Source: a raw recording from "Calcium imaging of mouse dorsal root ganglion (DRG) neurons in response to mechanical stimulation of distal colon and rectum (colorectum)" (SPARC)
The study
The authors harvest mouse colorectum with spinal nerves and attached T12 to S1 DRGs, keep them in warm Krebs solution, stimulate the colorectum mechanically (distension, mucosal shear) and then chemically, and image DRG neurons to characterise colorectal afferents and map where they lie.

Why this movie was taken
It is one of many recordings made to survey responses across ganglia; nobody chose it for what it shows. It is the T12 DRG of mouse 20200108 (male, 14.5 weeks, saline group). VGLUT2 sensory neurons express GCaMP6f (brighter when calcium rises); widefield, ex vivo. The stimulus, read from the file name, is fluid flow along the colorectal lining (20-30 ml/min in the record); onset times are not recorded. Top: fluorescence as deposited, reduced in size. Bottom: same field, aligned, each spot's rise over baseline relative to its surroundings (black none, white 4%), lightly smoothed in space and time; changes shared by the whole field are hidden, and movement, focus shifts or debris can light it up. Rings or crescents when tissue shifts are probably dust. 172 frames, 0 to 39.9 s; one in 14 of 2400 kept, so brief events can be missed. Scale is not recorded, and the record's pixel size and frame rate do not fit this file.

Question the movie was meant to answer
Do any neurons in this ganglion change their calcium signal during mucosal shear, and if so, where and when?

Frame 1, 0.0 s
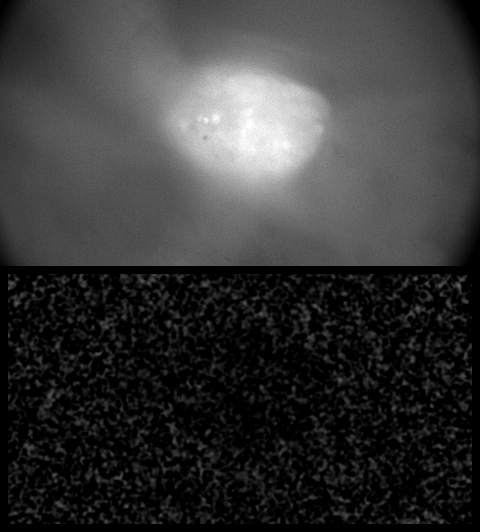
The T12 dorsal root ganglion houses the cell bodies of sensory neurons, each with an axon that splits toward the periphery and the spinal cord. A few of them probably reach the colorectum, since in mice colorectal afferents are concentrated in thoracolumbar and lumbosacral ganglia and are a small minority in each. Flow along the mucosa should deform their endings, open mechanically gated channels and, if threshold is reached, send spikes up the nerve. Spikes invading the soma open voltage-gated calcium channels, and GCaMP6f reports the calcium entry as a quick rise and a decay over a second or so. The experiment asks which VGLUT2 neurons do this during shear.

At present the ganglion appears to be at rest. It glows as a compact oval against dim surrounding tissue, with a small cluster of brighter spots toward one end that are probably superficial somata. Their steady brightness could reflect strong expression, higher resting calcium, shallow depth or autofluorescence, so it is not evidence of firing. The rise map shows only fine speckle, weaker over the ganglion because more light there means less relative noise, and no soma-sized spot stands out. Whether flow has begun is unknown.

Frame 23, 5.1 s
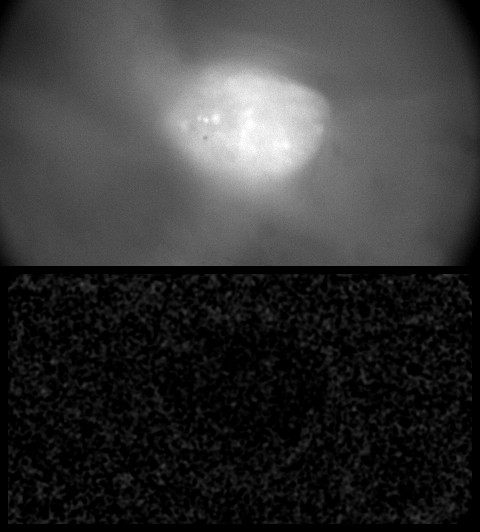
The ganglion's neurons remain quiet through the first five seconds. No soma-sized spot rises and holds above the speckle, and the cluster of bright probable somata keeps its brightness and arrangement, so none of these cells shows a detectable calcium load from a spike train. The overall drop in speckle since the start is probably the temporal smoothing having more frames to average, not a fall in neuronal calcium. A very faint trace along one margin of the ganglion follows the tissue outline rather than a cell, so slight movement is likelier than firing.

Silence here has several possible causes. Flow may not have started, the shear may be below threshold for any afferent in this ganglion, or T12 may hold few colorectal neurons, since in mice it lies near the rostral edge of the thoracolumbar supply. Single spikes or firing in deep somata could also go undetected in widefield imaging.

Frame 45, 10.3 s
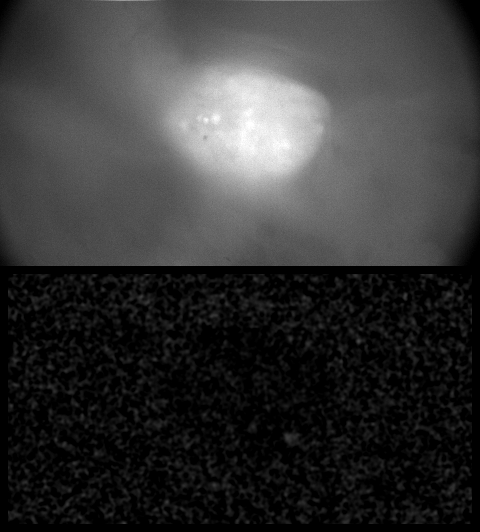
Two small groups of cells, or single neurons, near one long margin of the ganglion are probably taking up a little calcium, one after the other. A compact spot rises there from about 7 s, peaks near 8.5 s and is gone by 9.3 s. A second, somewhat larger spot begins farther along the same margin at about 8.6 s and is still holding at 10.3 s. The first, lasting about two seconds, would suit a short spike burst reported by GCaMP6f, with the calcium then being pumped out or sequestered. The second has not yet begun to clear, so it may involve repeated spikes.

Both rises are only about 1%, too weak to notice by eye in the direct fluorescence, although the direct signal at each place does rise by about that much over its surroundings. The ganglion shows no measurable shift, so slight movement at the sloping edge is unlikely. Weak signals like these could come from modest firing in somata blurred by overlying tissue, and at this size they remain candidates. The bright probable somata stay quiet, and without a flow onset neither candidate can be tied to shear rather than spontaneous firing.

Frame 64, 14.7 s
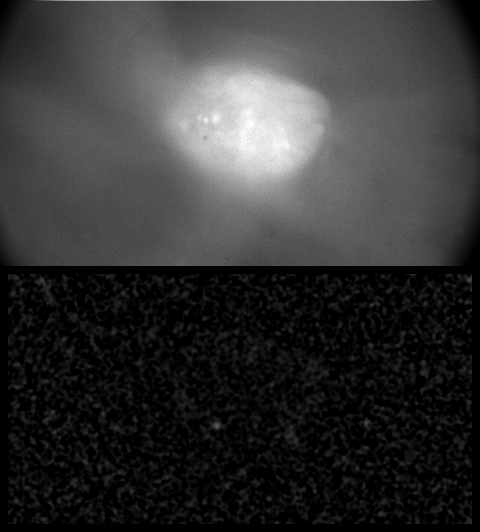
A third small cell is now probably taking up calcium near the same long margin, nearer the end of the ganglion with the bright probable somata. Its compact spot is barely present at 13.8-14.0 s and clearer at 14.7 s, reaching about 1-1.5%, and it is still climbing. A rise over about a second in a fixed, soma-like spot fits a spike burst in one neuron. A fainter speck also appears outside the ganglion, where no DRG somata are expected, so this brief spot alone is weak evidence.

The larger candidate keeps its calcium load throughout: it is strongest near 11.7-12 s, at up to 2% in direct fluorescence, then eases to about 1% by 14.7 s without moving. Six seconds of signal would require repeated firing or slow calcium clearance, since GCaMP6f usually returns to baseline within 1-2 s in DRG somata (PMC6513768). Neither the tissue's position nor its sharpness drifts over this time, so a deep, blurred soma firing weakly is likelier than creeping focus. The bright probable somata remain quiet, and neither signal can be tied to shear.

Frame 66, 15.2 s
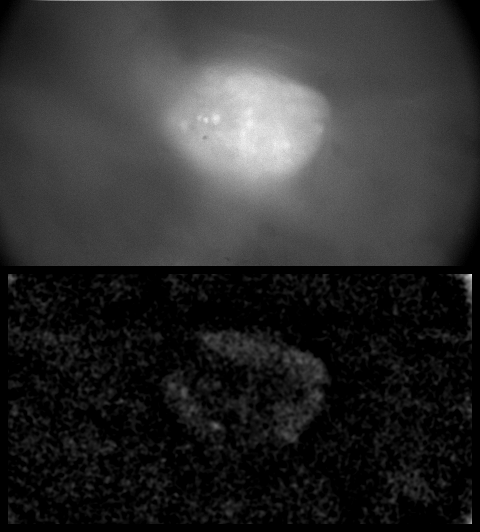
The ganglion's neurons do not fire together here; the preparation loses light. Within about 0.5 s the ganglion dims by about 7% in direct fluorescence and the fainter tissue around it by about 18%, while the tissue neither shifts nor loses sharpness. Because the dim surroundings lose proportionally more than the bright ganglion, the map draws a broad, faint band just inside most of the margin, and lights corners with no ganglion. A shared calcium rise should brighten the ganglion, and mucosal shear would be expected to recruit scattered somata from the small colorectal population, not a rim. Whether the lamp or stray light changed is unknown, and nothing links it to flow.

The compact candidate near the margin was present before the band and remains in place, still climbing slightly once the light loss is discounted, so the disturbance did not create it. The larger, diffuse candidate merges with the band by eye, but its own rise of about 1% over its surroundings persists, so both cells may still be loaded with calcium.

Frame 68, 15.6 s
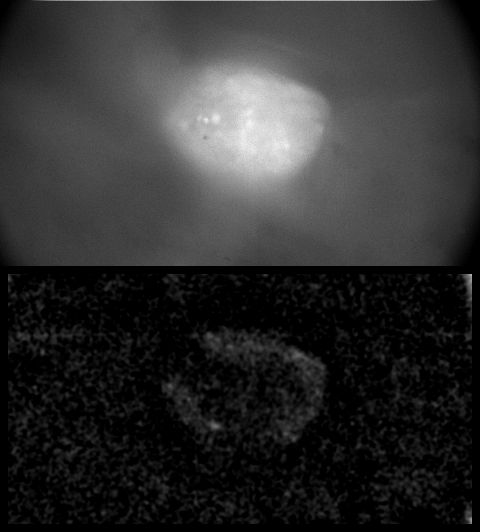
One small cell near the long margin is probably still holding a raised calcium load while the rest of the ganglion shows no separate response. Its compact spot stays in place and reaches about 1.5-2% by 15.4-15.6 s, about 1.6 s after it first appeared, standing out at the end of the band. If it is a neuron, calcium held this long suggests continued firing rather than one brief burst, since GCaMP6f should otherwise be decaying. The tissue stays still and the rise remains when the light loss is discounted, so displacement is not needed to explain it.

The rim itself persists on opposite sides but narrows a little toward the outer margin, while the patch outside the ganglion fades. The direct light is at its lowest at 15.4 s and starts to recover by 15.6 s, so the changing outline follows the lighting rather than many neurons firing. The bright probable somata stay steady, and no signal can be tied to shear.

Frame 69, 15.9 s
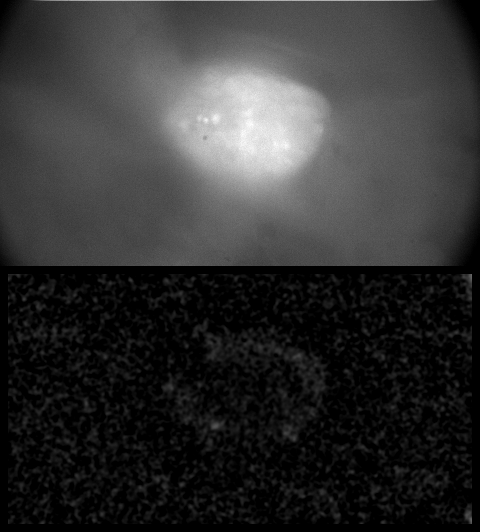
The ganglion is regaining its light, while one small cell near the long margin still holds raised calcium. The rim loses most of its strength within about 0.3 s, on opposite sides together, as the direct fluorescence of the ganglion and its surroundings recovers. The timing ties the band to the lighting. Many neurons firing together should leave calcium decaying at different rates from cell to cell.

The compact candidate does not fade with the rim. It is only a little dimmer, at about 1%, so the light change did not produce it. Nearly 2 s after it appeared, it is probably a neuron still firing or slowly clearing calcium. The larger, diffuse candidate also re-emerges faintly in the place it has held since before the band, which suits a weakly active, blurred soma better than drift, since the tissue has not moved. Neither can be tied to shear.

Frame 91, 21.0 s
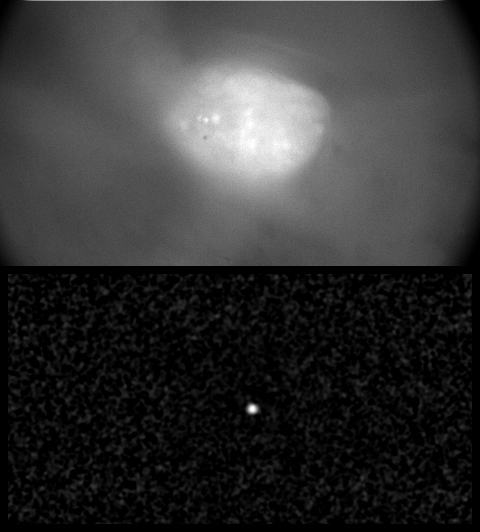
One neuron in the interior of the ganglion is now firing and loading calcium, the strongest response so far. Its soma-like spot is barely detectable at 19.4-19.6 s, clear at 20.1 s and at the top of the map's range by 21.0 s, when direct fluorescence puts it 5-6% above its surroundings. It stays round and fixed, away from the sloping margin, in steady light and still tissue. A climb lasting over a second suggests calcium summing across repeated spikes, although smoothing stretches the rise.

Before this, another cell inside the opposite long margin fires a clear, short burst. Its spot appears at about 16.1 s, peaks near 3% at 16.6-16.8 s, is down to about 1% by 17.5 s and clears by 18.2 s, as expected for GCaMP6f after a few spikes. It begins as the light returns but rises while the light is steady. The compact candidate brightens again with it, peaking near 2-3% at 16.3 s, and is gone by 18.0 s, so it too behaves like a bursting neuron. The larger, diffuse candidate fades more slowly, over 18-20 s. Several scattered cells have therefore been active, but shear and spontaneous firing cannot be separated without flow timing.

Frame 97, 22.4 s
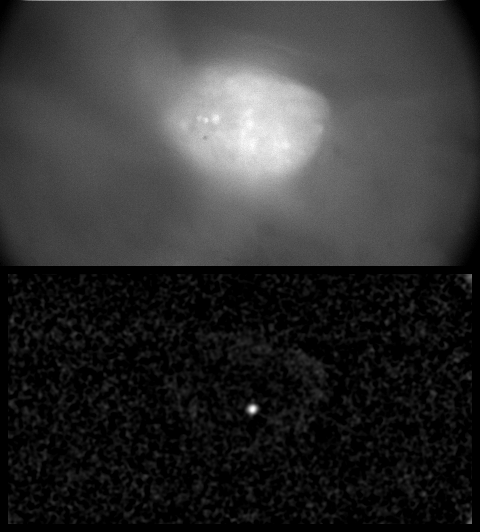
The interior neuron is still holding a high calcium load, about 3 s after its signal first appeared. Its soma-like spot stays round, fixed and at or near the map's upper limit through 22.4 s. After a single brief burst GCaMP6f should be fading by now, so continued spiking that balances calcium removal is the likeliest explanation. The map is clipped at 4%, but direct fluorescence supports this: it stays about 5-6% above the surroundings, with only a small dip near 22 s.

Around this cell the ganglion goes through a second, weaker light loss. A diffuse patch near the margin, away from the bright somata, comes first at about 21.2 s, as the light begins to fall. A rim then forms on opposite sides by 21.9 s, strongest at 22.2 s, when the ganglion is about 6% dimmer, and already fading at 22.4 s, with a corner outside the ganglion brightening too. The tissue does not shift, so lighting explains it better than shared firing or gut movement. The neuron rose well before this rim and does not follow it, which strengthens the case for real activity.

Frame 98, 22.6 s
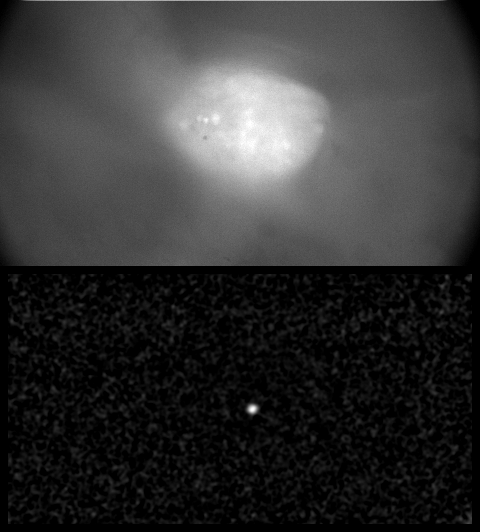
The interior neuron keeps its calcium load while the disturbance around it ends, so the two have now come apart at both onset and finish. The rim drops into the speckle within about 0.2 s, on all sides and in the corner outside the ganglion together, as the direct light across the field recovers. Calcium bound to GCaMP6f across many somata would be unlikely to clear that fast or so evenly, so returning light is the explanation.

The neuron's spot stays round, fixed and near the top of the map's range, with no change beyond flicker. Its signal therefore owes little to the rim, which supports real activity in one cell. The interval is too short to separate continued spiking from the start of a slow decay. No neighbouring soma joins it and the bright probable somata stay quiet, so any response here is still confined to one neuron, with its link to shear untested.

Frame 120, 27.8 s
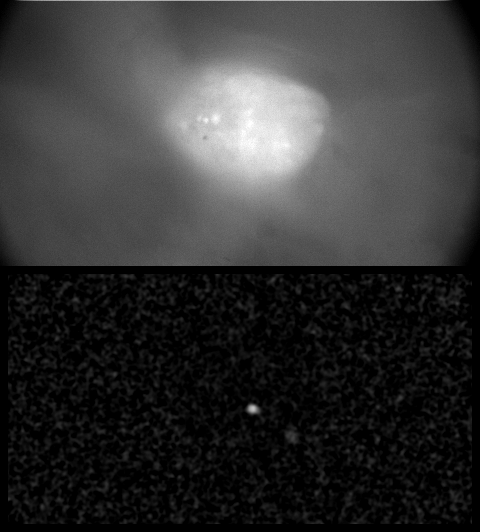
The interior neuron passes from its peak load into a slow decline. Its signal strengthens after 22.6 s, to about 6.5% in direct fluorescence at 23.3-24.5 s, then eases to about 5.5% by 26.1 s, hidden at first by the map's limit, and to roughly 4% by 27.8 s. A load kept up for some five seconds suggests repeated spiking, and the fall suggests that firing has slowed while pumps and intracellular stores clear calcium. Clearance is slow for GCaMP6f, so continued spikes are probably prolonging it. Adaptation of the ending or a change in flow could both lower firing.

The larger, diffuse candidate near the long margin becomes active again. In the place it occupied from about 8.6 to 18 s, a blurred spot rises from 24.5 s to a peak at 25.0 s, about 1% in the map and 2-2.5% in direct fluorescence, falls to half by 27.3 s and recovers slightly by 27.8 s. A rise over half a second at a repeated place, in still tissue, suits a deep, weakly firing soma better than drift. Neither signal can be tied to shear.

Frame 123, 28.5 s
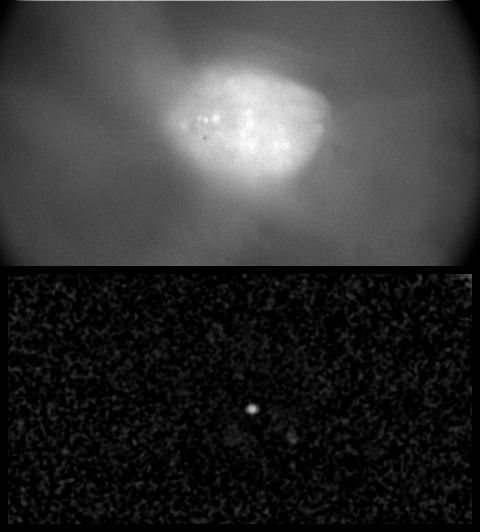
The interior neuron's recovery stalls. Its soma holds near 3% in the map, about 4% in direct fluorescence, through 28.5 s. If firing had stopped, GCaMP6f should have dimmed visibly over 0.7 s as calcium was cleared. A plateau suggests that slower residual spiking is balancing removal, although a large load clearing slowly is still possible. The cell is therefore probably firing less than at its peak rather than silent.

The broader candidate near the margin keeps a load of about 1% in the map; it looks patchy but stays in its place, which still fits a blurred, weakly active soma. A faint, diffuse patch also appears by 28.0 s between the neuron and the long margin and persists, with a corner outside the ganglion lighting up by 28.5 s, while the field is slightly dimmer than at 27.5 s. Diffuse patches with a lit corner accompanied the light loss around 22 s, so a third may be starting, but no rim has formed.

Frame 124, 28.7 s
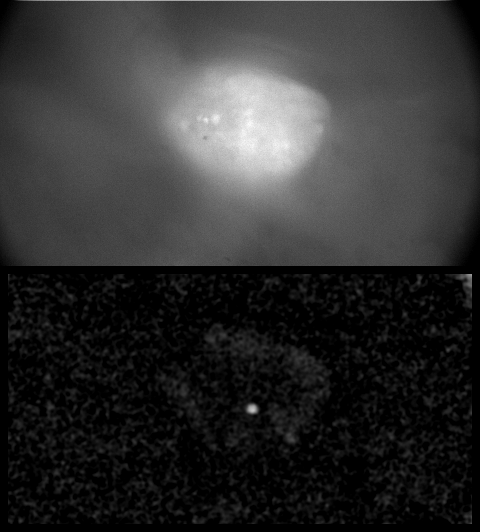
The ganglion loses light a third time, while the interior neuron keeps its calcium load. Within about 0.2 s a faint rim forms inside much of the margin, including opposite sides, as the corner outside the ganglion brightens and the whole field dims, the ganglion by about 6%. That bears out the build-up suspected at 28.5 s. The tissue again neither shifts nor loses sharpness, so a lamp or stray-light change explains the rim, and it gives no evidence of gut contraction or pulsing flow reaching the ganglion.

The neuron's spot stays round, fixed and near 3%, so its plateau is not a product of the rim. It was also silent during the first disturbance and began rising before the second, so the disturbances do not simply pace its firing. The broader candidate merges partly with the rim by eye, though its own local signal is little changed. No other soma clearly joins in.

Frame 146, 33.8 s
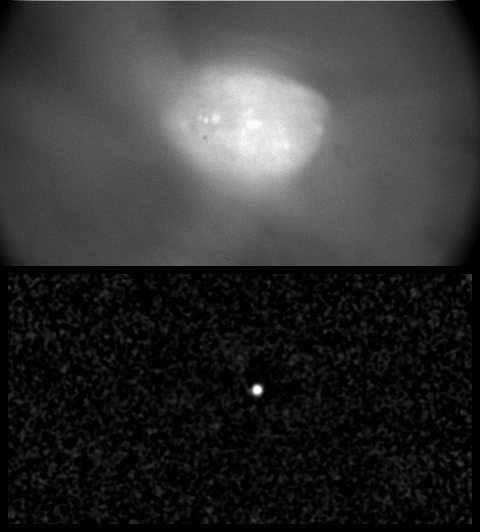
One neuron falls quiet and a close neighbour takes over, while a third cell near the margin fires again. The first interior neuron brightens to about 6% in direct fluorescence at 29.6-29.9 s, a real rise once the light loss is discounted, then falls to about 1% by 31.3 s and is nearly gone by 32.4 s. Because it can clear calcium within two seconds, its earlier plateau probably reflected continued spiking. The second soma, a short distance away, is barely visible at 32.2 s, clear at 32.9 s and at the map's limit by 33.4-33.8 s. The first spot faded in place, so tissue shift is unlikely to explain the handover. Different receptive fields or thresholds could stagger two afferents, but so could spontaneous bursts.

The compact cell near the long margin, active at 14-18 s, lights up again in the same place from about 31.3 s. It reaches 1.5-2% at 32.2-32.7 s, before the second interior neuron peaks, and is down to about 0.5-1% by 33.8 s.

The rim follows the lighting: the field is dimmest near 29 s and recovers gradually until 33.8 s, when the rim has gone and the second neuron is fully loaded.

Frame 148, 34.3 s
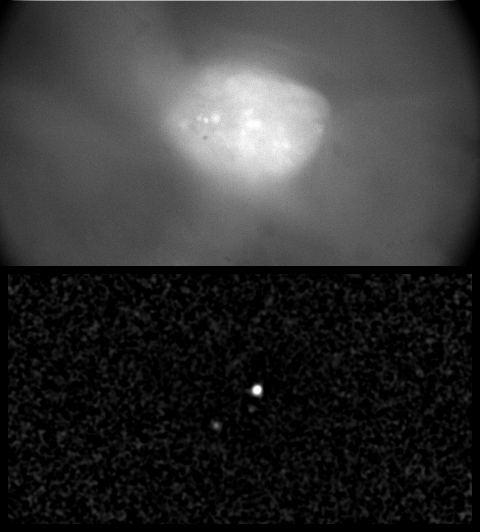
The marginal cell fires again while the central neuron stays loaded, so activity is staggered and overlapping rather than a simple handover. Its soma-sized spot, nearer a long margin toward the end with the bright probable somata, had sunk close to the speckle by 33.8 s after its burst near 32.5 s, and climbs back to about 1.5-2% by 34.3 s. With no rim present and the tissue steady, calcium entry during a second short spike train explains it better than movement.

The central neuron stays at the map's limit, probably still firing; the direct image is also saturated there, so whether its calcium is still climbing is hidden. A fainter spot beside it appears at 34.1 s and gets no stronger by 34.3 s. It lies exactly where the first interior neuron was, so that cell has probably fired a few more spikes.

Shared input from the gut could recruit afferents with different thresholds close together in time, but without a flow onset spontaneous firing remains possible.

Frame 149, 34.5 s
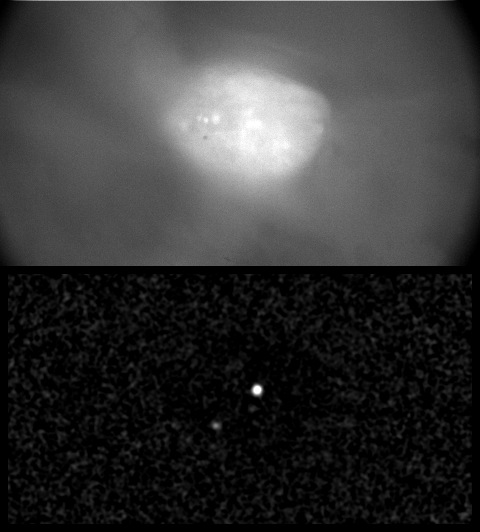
Both active neurons keep their calcium loads over this 0.2 s, so their firing overlaps rather than one replacing the other. The central soma stays round, fixed and at the map's limit, which hides whether its calcium is rising, level or beginning to fall. The neuron nearer the long margin holds at about 2%, perhaps slightly above 34.3 s but within flicker. Its earlier climb has therefore slowed or levelled off, as expected if calcium entry from a modest spike train is approaching balance with removal, though the interval is too short to be sure.

The faint spot beside the central cell remains at about 1%. A dark gap separates it from the bright soma, and it sits on the place of the first interior neuron, so weak renewed firing in that cell is likelier than spillover from its neighbour, though it barely exceeds the speckle. No rim appears, so lighting cannot account for the two clear signals. Their link to shear is still untested.

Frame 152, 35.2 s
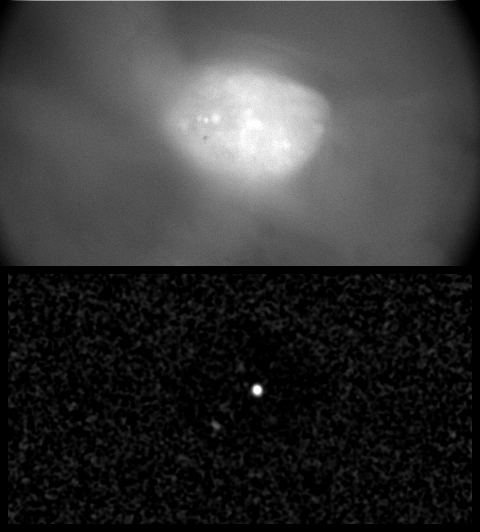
The two active neurons now part ways: the one nearer the long margin is clearing calcium, while the central one keeps its load. The marginal cell's signal falls from about 2% to roughly 1% by 35.0 s and is little changed at 35.2 s. The levelling I read at 34.5 s as entry balancing removal was therefore more likely the peak of a brief burst. A partial fall within half a second suits GCaMP6f once firing slows or stops. The spot also becomes slightly elongated, but at this strength noise could distort it, and no rim or tissue shift accompanies it.

The central soma stays round, fixed and at the map's limit, about two seconds after reaching it, so continued spiking is likely, although a clipped early decay would look the same. The faint signal at the first interior neuron's place sinks into the speckle by 35.2 s while its bright neighbour is unchanged. That argues against spillover and suits a weak, brief return of firing in the first neuron. The link to shear remains untested.

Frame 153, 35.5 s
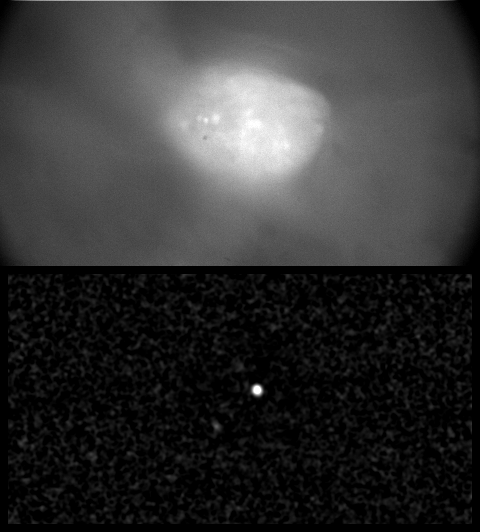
The ganglion's activity hardly changes over this 0.3 s: the central neuron keeps its calcium load and the cell nearer the long margin holds a small remainder. The central soma stays round, fixed and at the map's limit, now about 1.7 s after reaching it. Its predecessor cleared within a second or two, so continued spiking is still the likeliest explanation, though clipping could hide an early decline.

The marginal cell remains near 1%, with no decline beyond flicker since about 35.0 s. Its clearance has therefore slowed or paused, which could mean a few residual spikes or simply the slow tail of calcium removal. Its blurred outline changes slightly while its position does not, so the elongation I noted at 35.2 s is probably noise on a weak signal. No rim forms and no other soma clearly joins, so activity stays confined to these two cells, with no new evidence tying it to shear.

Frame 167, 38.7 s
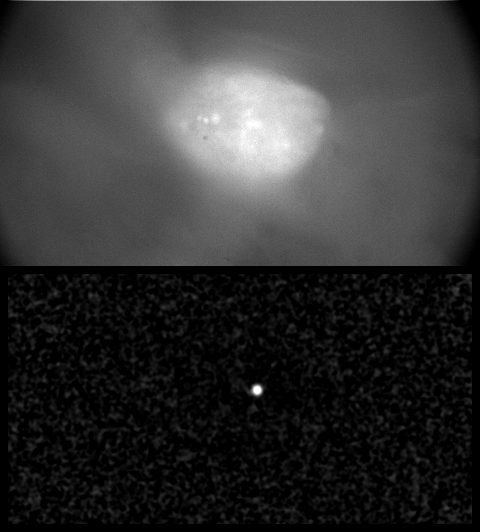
The central neuron is probably still firing, while two weaker cells flicker and subside. The central soma stays round, fixed and at the map's limit through 38.7 s, about 5 s after reaching it. Its predecessor fell from that limit to about 1% in under two seconds, so a hidden decay is now less likely than ongoing spikes replacing the calcium that pumps remove, unless the peak was very large. Such persistence would suit a slowly adapting afferent under steady shear, but also a spontaneously active cell.

The cell nearer the long margin sinks toward the speckle by 35.9 s, then returns to about 1% at 36.2-37.1 s in the same place and fades over the next second and a half. This is probably another short burst, so the cell is firing intermittently rather than simply clearing one load.

The first interior neuron's place also lights weakly at about 37.6-38.0 s, at around 1%, and nearly fades again. A few spikes there are likely, though the signal is near the noise.

A corner outside the ganglion brightens faintly around 38.3 s, but no rim follows by 38.7 s.

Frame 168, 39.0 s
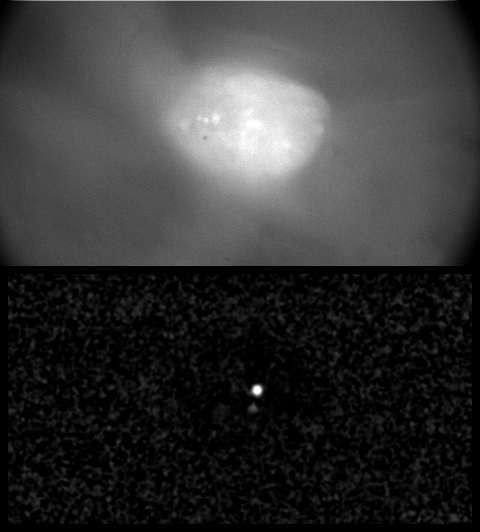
The first interior neuron is probably starting to fire again beside the central one. A small spot in its old place, separated from the central soma by a dark gap, is barely above the speckle at 38.7 s and reaches roughly 1% by 39.0 s. The central soma stays unchanged, so its own scattered light is unlikely to be the cause. The field brightens by about 4% here, but no rim or growing corner signal follows and the tissue stays still. A few spikes loading calcium into a modestly firing cell would fit. The spot is uneven rather than round, as noise could make a signal this weak, and it has not lasted long enough to count as a firm response.

The central neuron remains at the map's limit, now over 5 s after reaching it, so continued spiking is still likely. A fainter, diffuse patch toward the end with the bright probable somata barely exceeds the speckle and cannot be read as firing. Whether any of this activity reflects shear is still unknown.

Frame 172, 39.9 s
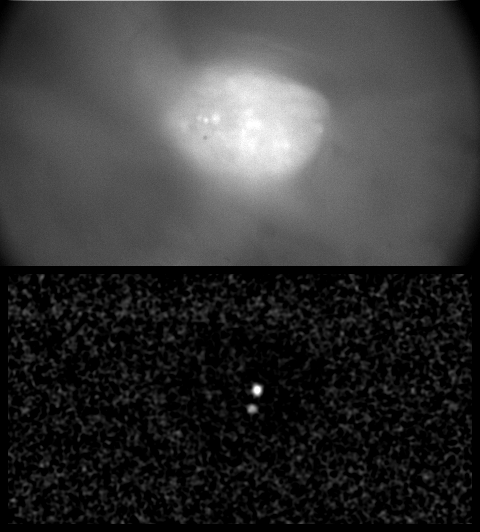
The first interior neuron is now firing again, so the movie ends with two neighbouring somata loaded with calcium. The weak spot I held back from counting at 39.0 s strengthens from roughly 1% to about 2-2.5% at 39.9 s, becoming compact and rounder in exactly the place this cell held at 20-31 s. A climb over a second suits calcium summing across a modest spike train. No rim forms, and the grainier background in the last frame reflects less temporal smoothing at the end of the recording, which cannot explain a rise that began earlier.

The central soma remains at the map's limit more than 6 s after reaching it, so sustained spiking is still likeliest; both the map and the direct image saturate there, so its decay is never seen. A few scattered neurons therefore change their calcium signal, the strongest two after about 19 s, in staggered, overlapping and in some cells repeated episodes. That would suit sparse colorectal afferents under shear, but without flow timing spontaneous firing remains possible.

